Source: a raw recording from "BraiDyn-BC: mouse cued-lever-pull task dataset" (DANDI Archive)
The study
Water-restricted, head-fixed mice were trained over 15 sessions to pull a lever with the right forelimb within 1 s of a tone and hold it for a water drop, while the dorsal cortex was imaged.

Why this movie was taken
It is one of many recordings collected to link cortex-wide activity with behaviour during learning; this excerpt was not chosen for its content and may be uneventful. Female VGluT1-Cre::Ai162 mouse VG1-GC#127, 194 days old, awake, training day 2. GCaMP6s in excitatory neurons is imaged through the intact skull and reports population calcium, not single cells. Left panel: blue-excited fluorescence. Right panel: blue minus violet dF/F against each pixel's 25th percentile, -5.8% (black) to +30.7% (white); brighter = more active, but some blood-flow signal remains on vessels. Olfactory bulbs top, visual cortex bottom, left hemisphere left. 199 frames, 0 to 59.4 s, about 0.3 s apart, each averaging 9 raw frames, so faster changes are blurred. No scale. Tones (0.2 s): 3.9 s (missed), 9.4 and 51.8 s (successful pulls); water: 10.0 and 51.9 s. Lever pulls and licks also occur between tones; the longest pulls are 10.0-14.5 and 52.2-59.4 s.

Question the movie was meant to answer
Does activity across the dorsal cortex change around tones, lever pulls, licking and water, and if so where and when?

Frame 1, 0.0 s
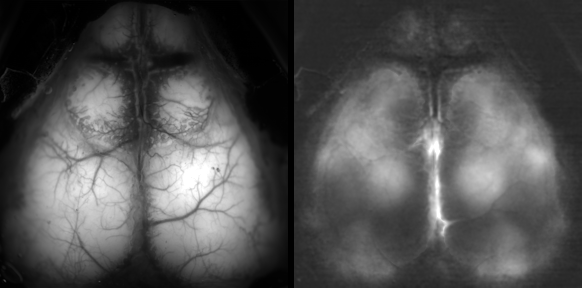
The dorsal cortex of this awake mouse lies beneath intact skull, with the olfactory bulbs in front, then frontal and motor areas, somatosensory cortex, and visual cortex behind; retrosplenial cortex flanks the midline. Excitatory neurons carry GCaMP6s, which brightens as calcium enters firing cells, so each spot pools the activity of many cell bodies and their processes. In other work, sensory and motor areas exchange signals through the thalamus, long-range cortical axons and the corpus callosum, which helps the hemispheres to act together. On training day 2, the experiment asks how tones, forelimb pulls, licking and water change this activity while the mouse is still learning.

Before the first tone, the cortex is already active in a patterned, roughly mirror-symmetric way. Activity is raised in frontolateral cortex, in a rounded patch in each hemisphere that is probably limb or trunk somatosensory cortex, and more weakly in posterior visual cortex, while medial posterior cortex, including retrosplenial areas, is lower. The lever is recorded as pulled from 0.0 s, so a self-initiated movement is probably under way; its motor drive, limb feedback and the arousal that goes with it cannot be separated in one frame. The brightest signal follows the midline sinus and its joining veins, so it more likely reports residual blood signal than neuronal firing.

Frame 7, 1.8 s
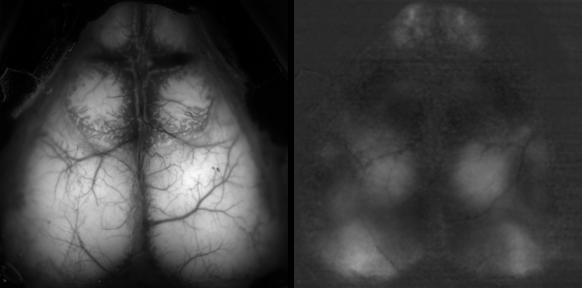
The cortex is leaving a broadly active state as a self-initiated movement ends; no tone has sounded yet. The lever is released at 0.6 s, the recorded licks fall at 0.2-0.4 s, and body movement is high only in the first two seconds. Frontolateral excitatory activity holds until 0.6 s, then falls close to background by 1.5-1.8 s, halving about every 0.4 s. GCaMP6s half-decay in other mice averages 0.36-0.65 s (PMC4177405), so firing there probably stopped soon after release.

Different areas quiet on different schedules. The paired, probably limb or trunk somatosensory patches outlast frontal cortex; the right one strengthens until about 0.6 s before weakening, perhaps reflecting lingering body or postural input. Left visual cortex instead becomes more active, from about 9% to 14%, while right visual cortex shifts its focus laterally and then weakens, so this is a redistribution rather than a uniform dimming. The olfactory bulbs also rise in a mottled pattern, peaking near 1.5 s, possibly as sniffing drives clusters of glomeruli. The midline sinus signal fades by about 1.5 s, probably reflecting a changing blood signal.

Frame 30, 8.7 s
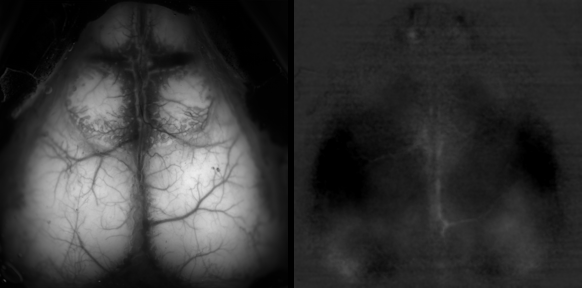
The cortex quiets, reactivates briefly, falls below baseline through the missed tone at 3.9 s, and recovers only when the mouse moves by itself. By 3.0 s the limb or trunk patches have faded while right visual cortex stays active. At 3.3-3.6 s, before the tone, paired medial frontal motor and lateral, probably barrel, areas activate, followed by retrosplenial cortex; a small whisk is a plausible guess. All fade in the frame holding the tone, and by 4.2-4.8 s lateral and central somatosensory cortex sink below baseline on both sides while left, then right, visual cortex activates. The mouse stays nearly still, so the tone's share in this is unclear.

Recorded licks at 5.0-5.8 s and a pull at 5.5-5.9 s bring broad activity back from 5.1 s. By 6.0-6.3 s frontolateral, orofacial and limb or trunk cortex lead, with the bulbs peaking at 6.6 s. At 7.5 s, after release and with no licking, activity passes to frontal motor and lateral cortex with weaker retrosplenial involvement, again suiting a whisk. By 8.7 s lateral cortex is below baseline. The sinus brightens at lick onset, at 5.1-5.4 s, and is gone by 6.0 s while neighbouring cortex is active, supporting a vascular origin.

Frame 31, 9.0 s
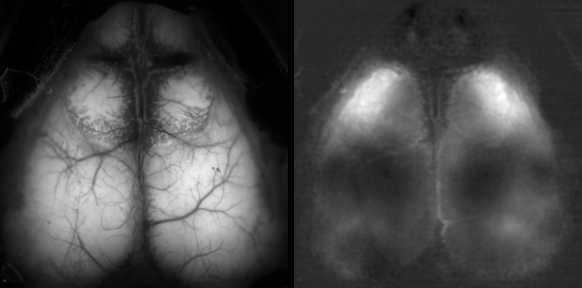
Excitatory neurons in frontolateral cortex fire together in both hemispheres, taking this region from near background to about 26%, the strongest activity of the frame, within one 0.3 s step. The next tone comes only at 9.4 s, so it cannot be the trigger. So steep a rise in a slow indicator implies a dense, synchronous burst, and its mirror symmetry suggests shared thalamic or callosal drive. The active zone probably includes anterolateral and tongue-jaw motor cortex; in other mice the latter drives licking and small preparatory jaw movements (PMC6859494). No lick has touched the sensor since 5.8 s and the lever has been still since 5.9 s, so this burst is not a response to a recorded lick or pull. A preparatory jaw or tongue movement that misses the sensor is a good guess, but an internally generated burst, or one linked to arousal, remains possible.

The burst is selective. Medial frontal cortex rises only modestly, and the central limb or trunk somatosensory region stays low, which gives little support for a whole-body movement. Lateral, probably barrel, cortex climbs out of its trough to slightly above background, so its suppression has at least partly lifted.

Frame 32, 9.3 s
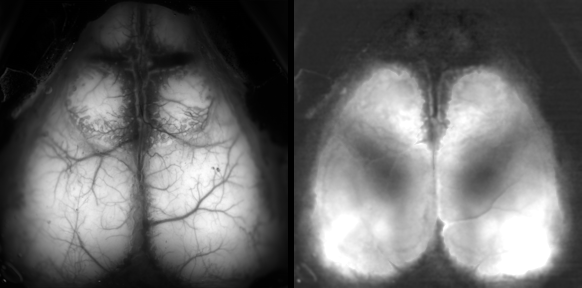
The burst becomes nearly cortex-wide within one 0.3 s step, as excitatory neurons in posterior cortex join the frontal ones on both sides. The strongest activity is now posterolateral, probably lateral visual areas and perhaps neighbouring auditory or temporal cortex, where it exceeds the display's upper limit, with a smaller focus just medial to it on the left. In front, activity spreads from the frontolateral zone into medial motor cortex, while its original core dims slightly. Retrosplenial cortex also rises. Central somatosensory cortex, probably limb or trunk, lags as an oblique trough that rises only to about 7%, and the olfactory bulbs stay near baseline, which argues against a simple illumination change.

This frame probably averages 9.3-9.6 s, so it holds both the 9.4 s tone and the first recorded lick at 9.5 s. A sound response and the start of licking could therefore both contribute posteriorly, and the lever has not yet been pulled. But the frontal burst began before the tone, so a rise in arousal or movement preparation, carried by thalamic, neuromodulatory or long-range cortical input, probably contributes part of the spread.

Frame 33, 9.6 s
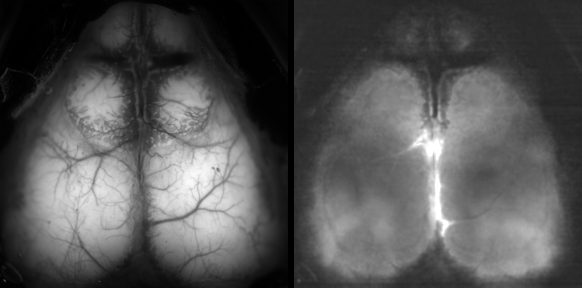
The near-cortex-wide activation collapses within one 0.3 s step. Frontal, lateral and posterolateral cortex lose roughly half of their signal on both sides, while the central somatosensory trough hardly changes, so this is not a uniform dimming. Weak foci remain in the probable visual areas, two on the left and a broader zone on the right, perhaps residual calcium where activity had been strongest. The olfactory bulbs rise slightly, possibly with sniffing.

Firing has probably dropped sharply. GCaMP6s half-decay in other mice averages 0.36-0.65 s with wide variation (PMC4177405), so halving in 0.3 s is at the fast end but does not by itself require a non-neuronal cause; residual blood signal may still add to it. The midline sinus and its joining veins had brightened with the cortical surge and now brighten a little more as cortex dims. In other mice, large midline veins lose blood quickly when movement starts (PMC11931294), which would absorb less light, and licking has just begun.

The 9.4 s tone and first lick at 9.5 s come just before this frame, whereas the long pull and water come at about 10.0 s. Tone-evoked suppression is possible; one trial cannot show it.

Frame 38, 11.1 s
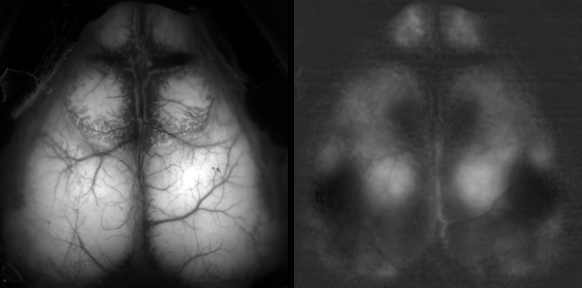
The cortex reorganises around the successful pull and water at about 10.0 s, replacing the near-uniform activation with a mirrored, region-specific pattern. Frontolateral excitatory activity builds from 9.9 s and peaks near 10.5 s, together with a small lateral zone that is probably orofacial somatosensory cortex. It then fades as the paired limb or trunk patches condense and become the strongest cortical activity by 11.1 s. Licking is recorded from 9.5 s through this whole interval, so it probably contributes to the first phase, but frontolateral cortex halves while licking goes on; licking's start or vigour, or tasting the water, may matter more than licking itself. Body movement is also high, so limb or postural feedback during the held pull probably drives the second phase. The patches are bilateral, and the right one is larger, so right-forelimb input alone does not explain them.

Meanwhile, probable barrel cortex sinks below baseline and medial frontal motor cortex falls to near background. Local inhibition or reduced whisking could explain the barrel trough, though residual blood signal may deepen it. Posterior visual cortex also quiets. The olfactory bulbs brighten late, perhaps with sniffing. The sinus signal fades separately.

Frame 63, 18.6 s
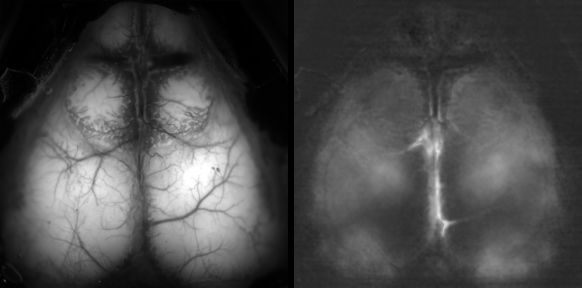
Limb or trunk somatosensory cortex stays active through the held pull and quiets after it ends, as expected if touch and posture during holding keep its excitatory neurons firing. The paired patches remain strong at 12.3 s while frontolateral cortex fades although licking continues to 14.3 s. They then weaken slowly, to about two thirds by the lever's release at 14.5 s, so adaptation or a postural change may also contribute; body movement is declining too.

Frontolateral and orofacial cortex re-engage from 14.1 s and peak at 15.0 s, as licking and pulling stop. No lick touches the sensor between 14.3 and 18.3 s, so licking for water does not explain the peak; chewing, swallowing or limb repositioning might. By 16.2 s the patches are nearly gone, and medial frontal, posterior visual and probable barrel cortex are active instead; the barrel area has reversed its earlier trough, possibly with renewed whisking. The olfactory bulbs outlast the pull but fall to baseline by 17.1 s. Frontolateral cortex is then below baseline, and left barrel and visual cortex stay weakly active.

By 18.6 s broad bilateral activity returns, including weaker limb or trunk patches, just after recorded licking and a brief pull at 18.3 s. The sinus brightens strongly too, so blood-flow change may inflate this rise.

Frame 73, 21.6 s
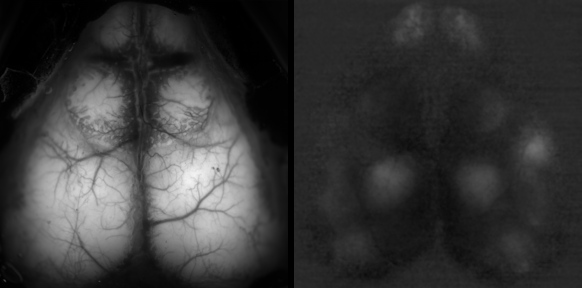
The cortex runs through a full activation and quieting cycle during self-initiated licking (18.3-20.6 s) and a pull (18.9-20.8 s), without tone or water, again ending in limb or trunk somatosensory cortex. Excitatory activity strengthens in frontolateral cortex and the paired patches by 19.2-19.8 s, while medial frontal cortex stays lower. Frontolateral activity then fades over about 1.5 s as licking ends, a pace compatible with GCaMP6s decay, and the patches shrink to compact, mirrored zones that outlast both it and the pull. The olfactory bulbs rise from 20.1 s, peak near 20.7-21.0 s, then weaken.

This order resembles that after the rewarded pull, so the 11.1 s note's sequence does not depend on tone or water. The shared events are licking and pulling, so mouth movement followed by limb and postural feedback is the likelier common cause, though the two overlap here.

A lateral focus in the right hemisphere, probably orofacial or secondary somatosensory cortex, persists at 21.6 s with little left counterpart, suggesting one-sided input, perhaps from the left face or body. The sinus signal is steady from 18.6 to 19.5 s and collapses by 20.1 s while the left patch is still bright, again separating blood signal from neuronal activity.

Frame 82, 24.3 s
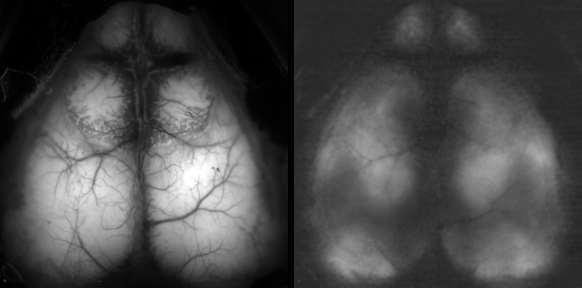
The cortex falls quiet, then restarts its frontolateral and limb or trunk pattern as the mouse licks (23.1-23.9 s) and pulls (23.1-24.1 s) by itself, so these activations recur with movement even when no tone or water comes. By 22.2 s the paired patches and the one-sided right lateral focus have faded, and lateral cortex, probably orofacial and anterior barrel areas, sinks below baseline, more deeply on the left. The right focus loses its signal within 0.6 s, a fall compatible with firing that stops abruptly, though blood signal may deepen the trough. Left visual cortex stays weakly active.

Activity begins to return at 23.1 s, first on the right, and is broad by 23.4 s. By 24.0 s frontolateral cortex, the limb or trunk patches and probable orofacial cortex are strong on both sides. Right visual cortex lags the left, catching up at 24.3 s as the bulbs brighten. Probable barrel, retrosplenial and medial frontal areas remain lower. The sinus brightens by 23.4 s, just after movement onset, but vanishes while cortex stays bright, and veins now cross active cortex as dark lines, supporting a tissue source.

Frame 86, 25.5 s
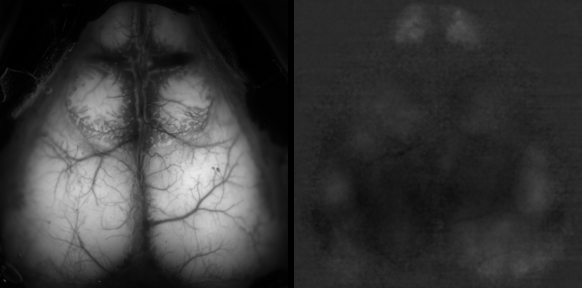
The bout winds down area by area, and this time activity passes beyond limb or trunk cortex to visual and probable barrel cortex. Frontolateral activity drops first, by 24.6 s, while the paired limb or trunk patches hold and right visual cortex strengthens. The patches then fade by 25.2 s, with visual cortex outlasting them, longest on the right.

At 25.2 s the lateral zone that was a trough at 24.3 s becomes a brief focus in each hemisphere, larger on the right, alongside faint paired activity in frontal motor cortex. This echoes the pattern after lever release at 16.2 s. In other mice, barrel and whisker motor cortex are reciprocally connected and active together during whisking, so a brief whisk as the body settles is a plausible guess.

By 25.5 s most cortex is quiet and central and posterior medial areas are below baseline, a depth to which blood signal may contribute. The olfactory bulbs weaken but remain active, suggesting their drive, perhaps sniffing, is partly independent.

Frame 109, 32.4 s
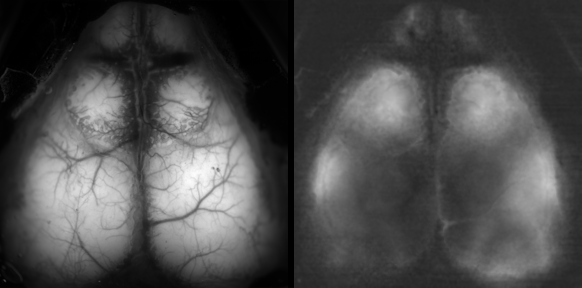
The cortex passes through a still pause, then two self-initiated movements and a strong activation that starts before the second, all without tone or water. At 26.4 s medial frontal and retrosplenial cortex are clearly active together, at about 9-11%, while central somatosensory cortex is low; by 27.3 s nearly all somatosensory cortex is below baseline. In other mice these midline areas are densely interconnected and often oppose sensory cortex at rest, and no lick or pull is recorded here. Licking and a pull at 27.5-28.1 s then bring frontolateral cortex and the limb or trunk patches up by 28.2 s; the patches outlast frontal cortex as the bulbs brighten at 28.8 s, repeating the earlier order.

Visual cortex sinks well below baseline by 30.0 s, perhaps through reduced drive plus residual blood signal. A single brief lick and pull at 30.5 s brings only weak frontolateral activity.

After near-silence at 31.2 s, a right posterolateral focus, probably posterior barrel or lateral visual cortex, grows at 31.5-31.8 s with right visual cortex and the olfactory bulbs, before the pull at 32.2 s. Frontal and lateral cortex join on both sides at 32.4 s as the mouse pulls and licks. Central somatosensory cortex lags, as at 9.3 s, so that pattern does not require a tone. Whisking, sniffing or arousal before the pull could drive the early phase.

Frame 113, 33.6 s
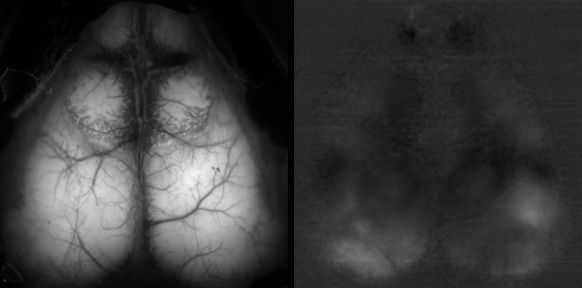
The bout ends as activity moves from frontal to posterior cortex and loses its mirror symmetry, after a short self-initiated pull (32.2-32.6 s) with brief licking. Frontal excitatory activity fades over about 0.9 s while central somatosensory cortex rises at 32.7 s, then narrows to compact paired limb or trunk patches by 33.0 s. The frontal-then-limb order recurs, but the patches are weak and nearly gone by 33.6 s, probably because a 0.4 s pull brings little body feedback.

Left visual cortex then strengthens, after a small focus at its front edge that is probably a higher visual area. On the right, a posterolateral focus grows at 33.3-33.6 s, probably posterior barrel, auditory or lateral visual cortex, with only a faint left counterpart. Separate local inputs to each hemisphere could explain this better than shared arousal alone.

Lateral somatosensory cortex just in front of the right focus sinks below baseline, with a weaker left trough; inhibition or residual blood signal could contribute. The olfactory bulbs, which rose before this pull, now dip below baseline, so here they led the bout rather than trailing it.

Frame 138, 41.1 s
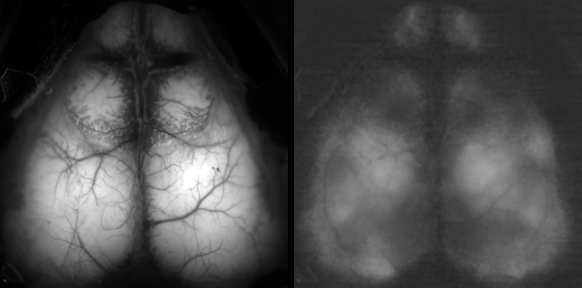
The cortex runs through two more self-initiated bouts, one ending in lateral cortex and the next building limb or trunk cortex, with a strong midline activation during stillness between them. At 34.8-35.4 s retrosplenial and medial motor areas are weakly active along the midline while central somatosensory cortex is low, as at 26.4 s; the right posterolateral focus persists until 35.1 s, so its local drive outlasts left visual activity.

Licking and a pull at 35.6-36.0 s bring broad, medially weighted frontal activity by 35.7 s, then paired limb or trunk patches at 36.3 s. These fade, and by 37.2 s activity lies in lateral bands, probably barrel and neighbouring sensory cortex, stronger on the left; whisking or facial movement is a plausible guess.

After widespread quiet at 38.1-38.7 s, medial frontal and retrosplenial cortex light up together at 39.0 s, at about 12% and 8%, then fade by 39.6 s. Body movement is at its lowest, so this cannot be limb feedback; an internal or preparatory signal is possible. Licking and a pull at 39.8-40.1 s follow. Orofacial cortex, stronger on the right, peaks at 40.5 s, and the paired patches reach about 15% by 41.1 s. The bulbs rise late in both bouts. The sinus brightens at 35.7 and 39.9 s, with each movement onset, so its signal is not a delayed blood response to the late phases.

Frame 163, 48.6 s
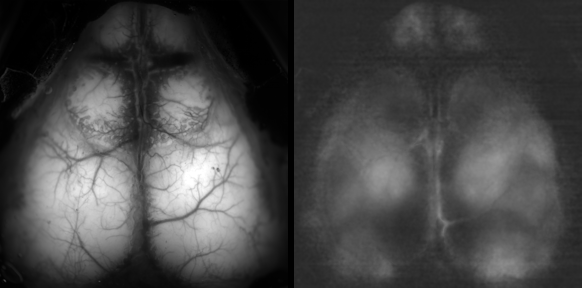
The cortex sustains limb or trunk activity for about 4 s while the mouse moves vigorously without a task cue, and frontolateral cortex follows licking rather than pulling. During a pull at 41.3-42.2 s without recorded licks, the paired patches rise to about 20% and visual cortex joins, yet frontolateral cortex falls below baseline on both sides. It recovers when licking starts at 42.7 s, peaks at 43.5 s during a second pull (42.9-43.8 s), and sinks again by 45.0 s as the patches persist. Body movement is the strongest of the movie so far, which fits limb and postural feedback to the patches and mouth movement for the frontal zone; inhibition or residual blood signal may deepen the frontal troughs. The olfactory bulbs peak near 42.6 s.

After near-quiet at 46.2 s, with weak posterolateral foci, probably posterior barrel cortex, licking (47.2-47.8 s) and short pulls (47.1-48.3 s) start a weaker cycle: diffuse frontolateral activity at 47.4-48.0 s, then compact patches and rising bulbs at 48.6 s. Posterior visual cortex is active, more on the right, while the parietal and retrosplenial zone in front of it stays low.

The sinus brightens through the first pull, peaks at 43.2 s, and rises again at 47.1-47.4 s with the next movement, so blood-volume or pressure changes may inflate these phases; the patches outlast it and look more securely neuronal.

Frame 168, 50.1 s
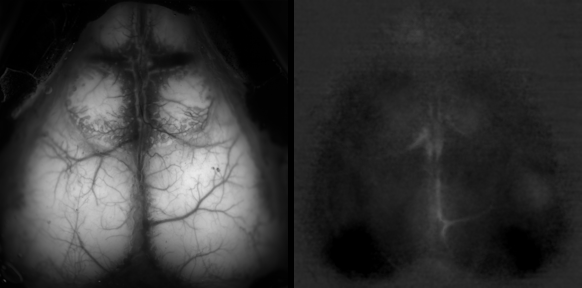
The weak bout ends by passing from limb or trunk cortex to barrel and frontal motor cortex, then the dorsal cortex falls quiet before the next tone at 51.8 s. Licking stopped at 47.8 s and the lever was released at 48.3 s. Frontolateral activity sinks below baseline by 49.2 s while the paired limb or trunk patches and olfactory bulbs persist. At 49.5 s the patches fade as a strong right lateral focus, probably posterior barrel cortex, peaks with a weaker, diffuse left counterpart and paired frontal motor foci. This repeats the 25.2 s pairing, again stronger on the right and again about a second after release, and strengthens the guess of a whisk, perhaps with more input from the left whiskers. All of these foci weaken by 49.8 s.

Visual cortex meanwhile drops below baseline, becoming deeply dark on both sides by 50.1 s, as at 30.0 s. The right side falls steadily over about 0.9 s, from about 4% to -5%, a pace that reduced drive or inhibition could produce, though residual local blood signal may add depth. The sinus signal stays fairly steady and does not track these changes.

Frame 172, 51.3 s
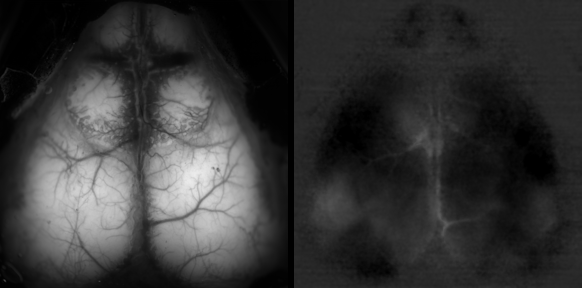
The cortex stays mostly quiet before the 51.8 s tone, but its suppressed zone shifts from visual to lateral sensory cortex. Visual cortex is deepest at 50.4 s and then recovers, incompletely, as retrosplenial cortex rises weakly on both sides, strongest at 50.7-51.0 s. As at 26.7 and 34.8 s, midline activity coincides with low sensory activity, which fits a pause between movements.

Frontolateral and probable orofacial or anterior barrel cortex then sink well below baseline on both sides by 51.0-51.3 s, perhaps through reduced facial input or local inhibition, with residual blood signal adding depth. The olfactory bulbs also fall below baseline from 50.4 s, possibly with less sniffing.

At 51.3 s a posterolateral focus, probably posterior barrel cortex, emerges with a medial frontal motor focus, both stronger on the left. The pairing still suits a small whisk, but the reversed side argues against the consistent left-whisker bias suggested at 50.1 s. The tone has not sounded, so none of this is a response to it.

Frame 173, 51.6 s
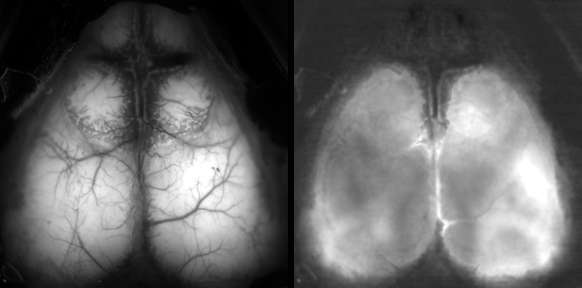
Excitatory activity surges across nearly the whole dorsal cortex within one 0.3 s step, this time more strongly in the right hemisphere. Right lateral cortex, probably barrel and neighbouring somatosensory areas, turns from part of the deepest trough into the strongest activity, about 30%, alongside a right frontal motor focus. The 51.3 s foci favoured the left, so the stronger side is not fixed; a vigorous whisk or asymmetric facial movement is a plausible guess.

On the right, probable higher visual areas form an active ring around a lower centre that may be primary visual cortex, while the left has a small medial focus and an active posterolateral edge. Central somatosensory and parietal cortex lag on both sides, and the olfactory bulbs change little, much as at 9.3 s.

This frame probably averages 51.6-51.9 s, so it holds the tone, a brief pull and the first lick, all recorded at 51.8 s. A tone response and the movement therefore cannot be separated. So strong a mean over a frame that is mostly before the tone suggests that activity began earlier, with arousal or movement preparation, as the frontal burst did at 9.0 s. The uncued activation at 32.4 s was less than half as large and built over about 0.9 s, so it is only a loose parallel. The sinus brightens too, so blood flow may contribute.

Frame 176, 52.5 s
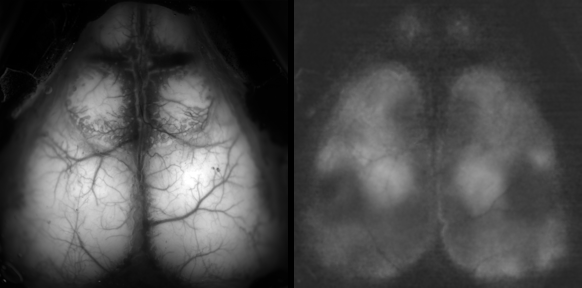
The cortex passes from the broad surge into the pattern seen after the first rewarded pull, with limb or trunk and orofacial cortex outlasting everything else. The right lateral and frontal motor foci weaken by 51.9 s. The paired patches then hold their signal while surrounding cortex fades, standing out sharply by 52.5 s beside small lateral, probably orofacial, foci. Licking is recorded from 51.8 s and the long pull begins at 52.2 s, so limb and postural feedback plus licking is a likely drive; body movement is high. Frontolateral activity is slightly stronger on the left, compatible with right-forelimb use, but the patches are nearly symmetric.

Barrel cortex falls into a bilateral trough relative to its surroundings, still just above baseline, and the olfactory bulbs begin to brighten, as at 11.1 s. A lick and short pull are recorded with the tone itself, and water follows by only 0.1 s, so the mouse was probably already moving or preparing, which favours that reading of the 51.6 s surge over a pure tone response. Right lateral cortex roughly halves in each 0.3 s step once the pull begins, the fast end for GCaMP6s, and the sinus fades too, so residual blood signal may contribute.

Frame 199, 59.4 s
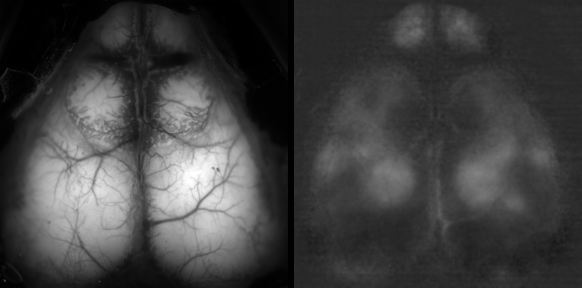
Limb or trunk somatosensory cortex stays active on both sides for nearly 7 s, through the whole long pull, probably because holding the lever and bracing the body keep sensory input arriving; recorded body movement stays above average throughout. This persistence weakens the 18.6 s suggestion that adaptation ended the earlier response; a postural change fits better, since body movement fell late in that first pull. The right patch often extends obliquely toward orofacial cortex, perhaps into forelimb cortex, so right-forelimb input alone still cannot explain the activity, and similar patches arose without long pulls.

Frontolateral cortex drops from its early level and then wavers between about 3% and 7% without fading out, while medial frontal motor cortex stays low. Licking is recorded through almost the whole hold, although no second drop came, so the waver may follow lick vigour rather than pauses. The barrel trough is deepest on the right at 53.7 s, then becomes shallower; right visual foci fade. The olfactory bulbs strengthen to 58.5 s, perhaps with sniffing. The sinus brightens and fades while the patches persist, supporting their neuronal origin. At 59.4 s a small right focus appears behind and lateral to the patch, probably barrel or trunk cortex.

